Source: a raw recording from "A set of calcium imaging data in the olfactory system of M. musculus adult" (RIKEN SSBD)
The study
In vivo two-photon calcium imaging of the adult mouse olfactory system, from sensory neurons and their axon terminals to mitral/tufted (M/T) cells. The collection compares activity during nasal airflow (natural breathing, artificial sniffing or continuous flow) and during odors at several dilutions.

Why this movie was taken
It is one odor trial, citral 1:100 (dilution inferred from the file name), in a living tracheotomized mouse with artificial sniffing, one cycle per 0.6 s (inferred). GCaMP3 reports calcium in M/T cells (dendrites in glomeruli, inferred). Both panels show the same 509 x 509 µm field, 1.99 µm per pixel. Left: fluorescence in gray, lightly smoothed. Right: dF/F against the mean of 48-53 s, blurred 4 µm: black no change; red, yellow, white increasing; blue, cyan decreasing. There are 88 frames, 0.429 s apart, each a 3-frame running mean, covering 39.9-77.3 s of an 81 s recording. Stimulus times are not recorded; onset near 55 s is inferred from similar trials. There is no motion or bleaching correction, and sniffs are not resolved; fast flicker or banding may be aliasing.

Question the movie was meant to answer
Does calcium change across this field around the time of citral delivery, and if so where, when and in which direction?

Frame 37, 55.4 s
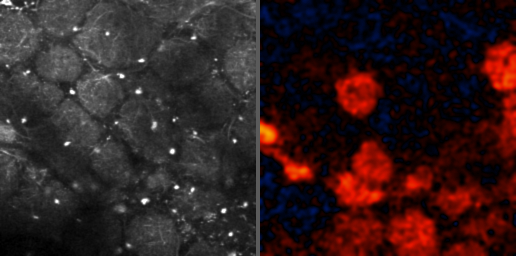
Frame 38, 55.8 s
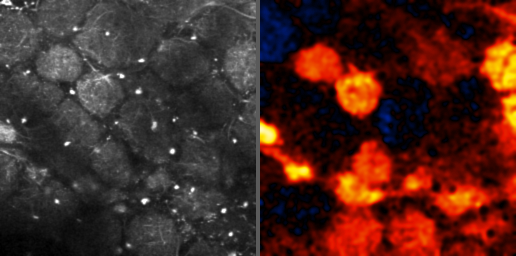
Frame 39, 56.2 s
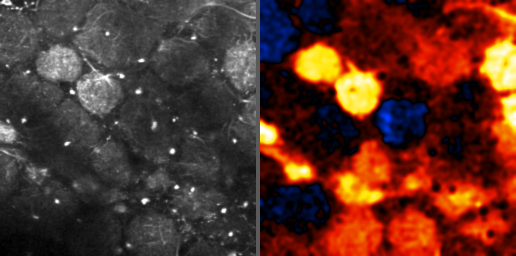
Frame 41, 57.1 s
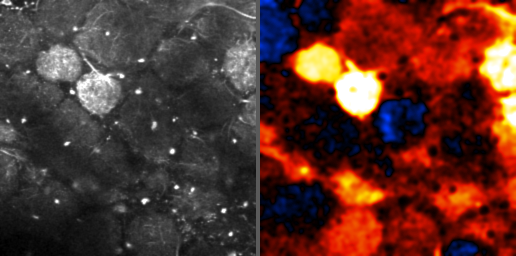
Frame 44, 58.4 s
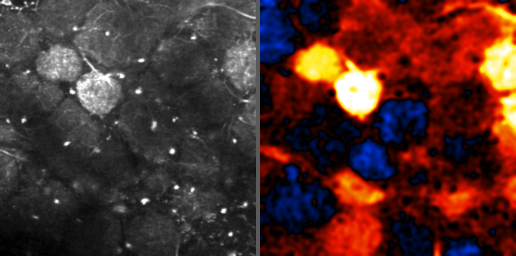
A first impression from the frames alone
Brief citral excitation flips to a glomerulus-wide calcium fall that outlasts the probable odor end by about 10 s. Frames: M/T tufts of the central glomerulus rise about 40% by 56.2 s, cross baseline between 57.1 and 57.5 s, and stay about 12-19% low with sharp glomerular borders to 77.3 s. The lower-edge tufts also flip. Glomeruli suppressed without prior excitation (corner, beside the pair) leave suppression by about 69 s, so the lasting fall goes with having been excited first. Knowledge: fast GABAergic inhibition alone rarely lasts this long. Inference: lost airflow-driven or spontaneous input after depolarization block or adaptation of the sensory axons, presynaptic GABA-B/D2 suppression, or an M/T afterhyperpolarization. A non-calcium cause such as activity-driven acidification dimming GCaMP, or a local blood-volume change, is not excluded.

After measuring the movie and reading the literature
Brief smell response, then seconds of glomerular quiet
In one mouse given strong citral, three of about ten briefly excited smell-processing spots then became dimmer than before the smell and stayed so for at least nine seconds after it seemed to end, in both trials; the clearest one also lost its normal flicker.

What could not be tested comes first: there is no blank, low dose, second field or second mouse, no record of sensory axons or glutamate, and no sniff trace. The cause is therefore inferred, and the claim covers three sites in one field over two trials.

The observation itself holds. In the pear-shaped glomerulus calcium rises about 40% at presumed citral onset, crosses baseline by 57.5 s and stays 14-19% low to the last frame. A lower-edge tuft and a small left tuft do the same. All three repeat at the same places in a second trial. The border is sharp and measured motion is under half a pixel.

Neighbours mark the odor's end near 68 s: a suppressed corner glomerulus returns to baseline and a sustained responder collapses. The pear ignores that moment, so its fall outlasts the odor by at least 9 s.

The pear also goes quiet. Activity shared by its two halves falls at least four-fold in both trials, and its variance drop is larger than in any random disc tested. Many glomeruli fluctuate at 0.66 Hz, exactly where a 0.6 s sniff should alias at this frame rate; in the pear this band falls from about 1 to 0.05 or less after odor, while merely suppressed neighbours keep or regain it. Simple dimming would cut variance by only about a third.

Several measurements cut against a tidy story. About seven of ten briefly excited sites do not stay low. Two of these, low2 and edgeL, lose fluctuation without a clear mean fall. The small left patch loses fluctuation in only one trial, and the lower-edge site shows no clear sniff-band peak to lose. None of eight patches suppressed without excitation stays low, so the first reader's contrast is in the right direction, but three of ten against none of eight is too few to call an association.

The best explanation is lost ongoing excitatory drive after a brief strong response, perhaps through depolarization block or adaptation of the sensory neurons. Lasting inhibition inside the glomerulus remains possible.

The nearest paper I opened, PMC8059884, reports biphasic glomerular glutamate and links suppressed M/T calcium to reduced glutamate, with sensory adaptation as one proposed cause. Peripheral after-effects lasting minutes (PMC4585128) and airflow-dependent resting calcium (PMC13116878) are also known. What remains is the persistence beyond odor end and, in one glomerulus, the joint loss of tonic level and rhythm. The likely source paper was not readable and Figure S4A-B may plot it. Stopping the artificial sniff, or imaging sensory axons in the same field, would decide.

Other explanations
1. Lasting inhibition within the glomerulus, presynaptic (GABA-B/D2) or postsynaptic: about 25%. For: confined to a glomerulus; would also remove fluctuation. Against: flat for about 19 s with no change at odor end. Not excluded.
2. M/T afterhyperpolarization or postsynaptic block: about 12%. For: follows excitation. Against: G1 and G2, strongly excited, show no fall by 77.3 s, though they had not finished responding.
3. Citral lingering in the nose as an inhibitor of these receptors: about 8%. For: G2 is still active after offset. Against: receptors first excited; other glomeruli switch at once.
4. Lateral inhibition from still-active G2: about 5%. Against: beside and leftmid, touching G2, rise above baseline after offset.
5. Acidification, blood absorption, focus or bleaching: about 5%. Against: border sharp to about 10 um, shift at most 0.45 px, repeat trial; a 17-20% dimming alone would cut variance by only about a third. For: no independent reference channel, and a local axial shift is not measured.

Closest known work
Nearest opened: PMC8059884. Glutamate and calcium imaging of M/T glomeruli; biphasic excited-and-suppressed glutamate in 3.5% of glomerulus-odor pairs; suppressive calcium usually accompanies reduced glutamate, with sensory adaptation among proposed causes. Same: biphasic glomerular signal and loss-of-drive explanation. Differs: odors of 2-4 s and suppression scored only to 0.5 s after offset. Left as new: the fall outlasting odor end by at least 9 s in 3 sites, and lost ongoing fluctuation with it, clear in 1.
PMC4585128 (opened): after 30 s odor, responses to test pulses are reduced for minutes, attributed to the periphery; not a fall below resting calcium.
PMC13116878 (opened): resting glomerular calcium depends on sensory spiking and airflow; no odor-triggered loss in the passages read.
PMC5719977 (opened): mitral adaptation to about half of peak in 40 s odor; no undershoot in the passages read.
PMC4219419 (opened): tufted cells adapt quickly.
PMC11908152 (opened): more odor, more suppression in M/T glomeruli, explained by inhibition.
PMC5890244 (opened), PMC7335155 (opened): mixed response polarity; receptor antagonism.
Lecoq 2009 (PMC6666444, not available): fast peripheral adaptation at high concentration, as described; probably the nearest mechanism, unread.
Only passages around search words were read in each.

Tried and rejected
'Excited first, therefore lastingly low': not supported as a rule; 3 of about 10 sites, 5-7% of pixels with early dF/F above 0.2, and early-late correlation is positive, +0.38 to +0.42.
'Mean fall and fluctuation loss always go together': rejected by low2 and edgeL.
Leftmid and corner also lose alias power during the odor, but regain it after, so only the post-odor loss is distinctive.
Pre-odor fluctuation as predictor of the fall: r = -0.17, weak.
Bright puncta as a calcium-insensitive reference: many saturated, several dim by 10-20%; inconclusive.
Processing of the data: the 3-frame running mean blurs onset times by about 0.4 s and weakens a 0.66 Hz signal about five-fold, equally before and after, so it cannot create a 19 s fall or its fluctuation loss. The 48-53 s reference does not create it: 40-46.5 s is the same. Unsubtracted offset makes the fall look smaller. The excerpt hides 0-39.9 s and recovery after 77.3 s. One plane hides axial movement.

